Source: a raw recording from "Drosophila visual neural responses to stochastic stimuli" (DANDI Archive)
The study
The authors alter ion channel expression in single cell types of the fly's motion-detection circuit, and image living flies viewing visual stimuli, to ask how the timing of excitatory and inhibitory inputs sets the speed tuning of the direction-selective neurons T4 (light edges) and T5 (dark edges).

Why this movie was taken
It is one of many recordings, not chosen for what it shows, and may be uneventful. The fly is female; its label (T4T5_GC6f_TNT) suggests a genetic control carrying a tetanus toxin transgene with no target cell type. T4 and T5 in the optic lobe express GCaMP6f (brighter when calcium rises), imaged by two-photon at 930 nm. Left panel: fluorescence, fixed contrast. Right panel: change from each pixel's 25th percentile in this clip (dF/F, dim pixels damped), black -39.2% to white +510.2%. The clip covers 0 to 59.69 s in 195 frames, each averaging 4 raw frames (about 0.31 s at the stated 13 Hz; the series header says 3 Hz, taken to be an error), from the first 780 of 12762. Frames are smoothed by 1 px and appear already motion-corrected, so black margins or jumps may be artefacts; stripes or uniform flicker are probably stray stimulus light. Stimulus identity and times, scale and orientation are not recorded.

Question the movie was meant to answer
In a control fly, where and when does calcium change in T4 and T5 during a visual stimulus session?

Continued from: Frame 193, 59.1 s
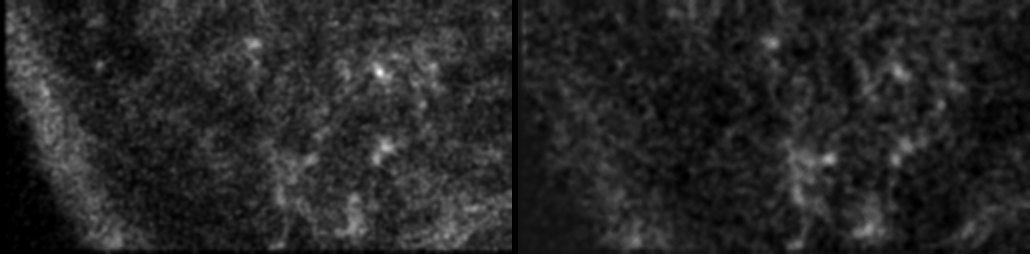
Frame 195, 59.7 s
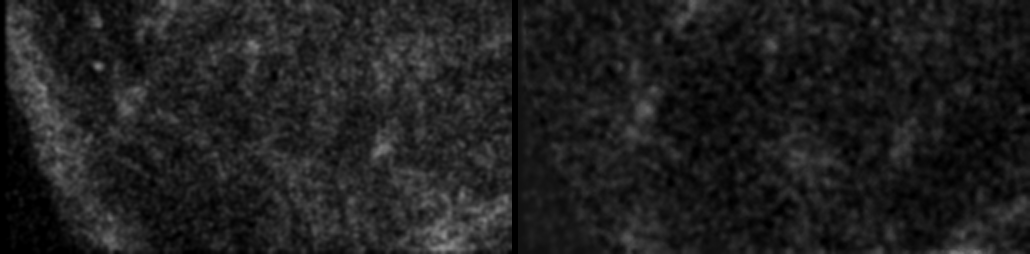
The T4/T5 terminals lose most of their calcium signal within 0.6 s, so the last response is brief. The central swellings fall by 59.4 s and are a diffuse haze near noise by 59.7 s. One bouton-like spot at their far edge dims without moving, as do the brightest far-side spot and another nearer the centre. Fading in place fits closed channels and calcium clearance.

The central branches rearrange into a partial ring at 59.4 s, a cluster farther out vanishes, and the far fibres sharpen and then blur, so a small focus shift may speed the disappearance. A far-side swelling keeps visible fluorescence with little dF/F, so it is probably near its resting level.

A patch beside the edge strip brightens modestly at 59.7 s, at the place where the first outward sweep began at 11.1 s, again just after a scattered response had faded. It could be the start of another sweep, but one frame cannot show that.

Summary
T4 and T5 compare excitatory and inhibitory inputs that arrive from neighbouring points in visual space with different delays. Preferred motion depolarizes them and admits calcium, which GCaMP6f reports. In this probable control fly, calcium rose mainly in four travelling waves, each crossing the neuropil in about 3 s while any one site stayed strongly active for about 0.6 s. Two waves ran away from the edge strip (11.1 to 14.2 s and 22.8 to 26.5 s), and two ran back toward it (32.9 to 36.0 s and 45.2 to 48.3 s). The strip was swept along its length in the first and third waves but stayed nearly silent in the second and fourth. Scattered, loosely inward responses came at 8.3 to 10.5 s and 56.6 to 59.1 s. After the first and third waves, terminals at the far limit stayed raised and flickered. Sweeps came at closely similar times in another control fly, so edges crossing the retinotopic map are the likely driver. Brain movement was small, about a tenth of the strip's thickness at most.

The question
Largely answered for where and when. Calcium moved in order through compact groups of bouton-like swellings in the central and far neuropil, and through the strip in two of the four waves, rather than rising everywhere at once. The best evidence is the continuous order in both directions, fading in place, landmarks that hardly moved, and repetition at the same times in another fly. The small sideways steps near 26.5 and 35.4 s affect only fine detail and the strip's rim, though slight changes of depth cannot be excluded. Without stimulus records or anatomical orientation, the movie cannot assign responses to T4 or T5, a subtype or a layer, or show speed tuning.

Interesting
1. The outward waves shared sites with each other, as did the strip-ward waves, but the two directions shared few. Oppositely tuned subtypes in neighbouring lobula plate layers probably answer opposite motion. Confidence is high for the reversal, moderate for the subtypes. Aligning responses to stimulus direction in identified layers would test this.

2. The strip joined only alternate waves. It may hold T4 dendrites in medulla layer 10, driven by light edges, while the other waves are dark edges acting on T5. A thin neurite beside it lit as the first and third waves passed, as a T4 axon might. Confidence is low to moderate. Labelling T4 and T5 separately and showing single light and dark edges would test this.

3. Far-limit terminals flickered about every one to two seconds after the strip-crossing waves and were quieter after the others. A lasting change in screen brightness may hold some T4/T5 cells near threshold, or this may be spontaneous activity. Confidence is low. Holding the screen at light and dark levels for longer would separate these.

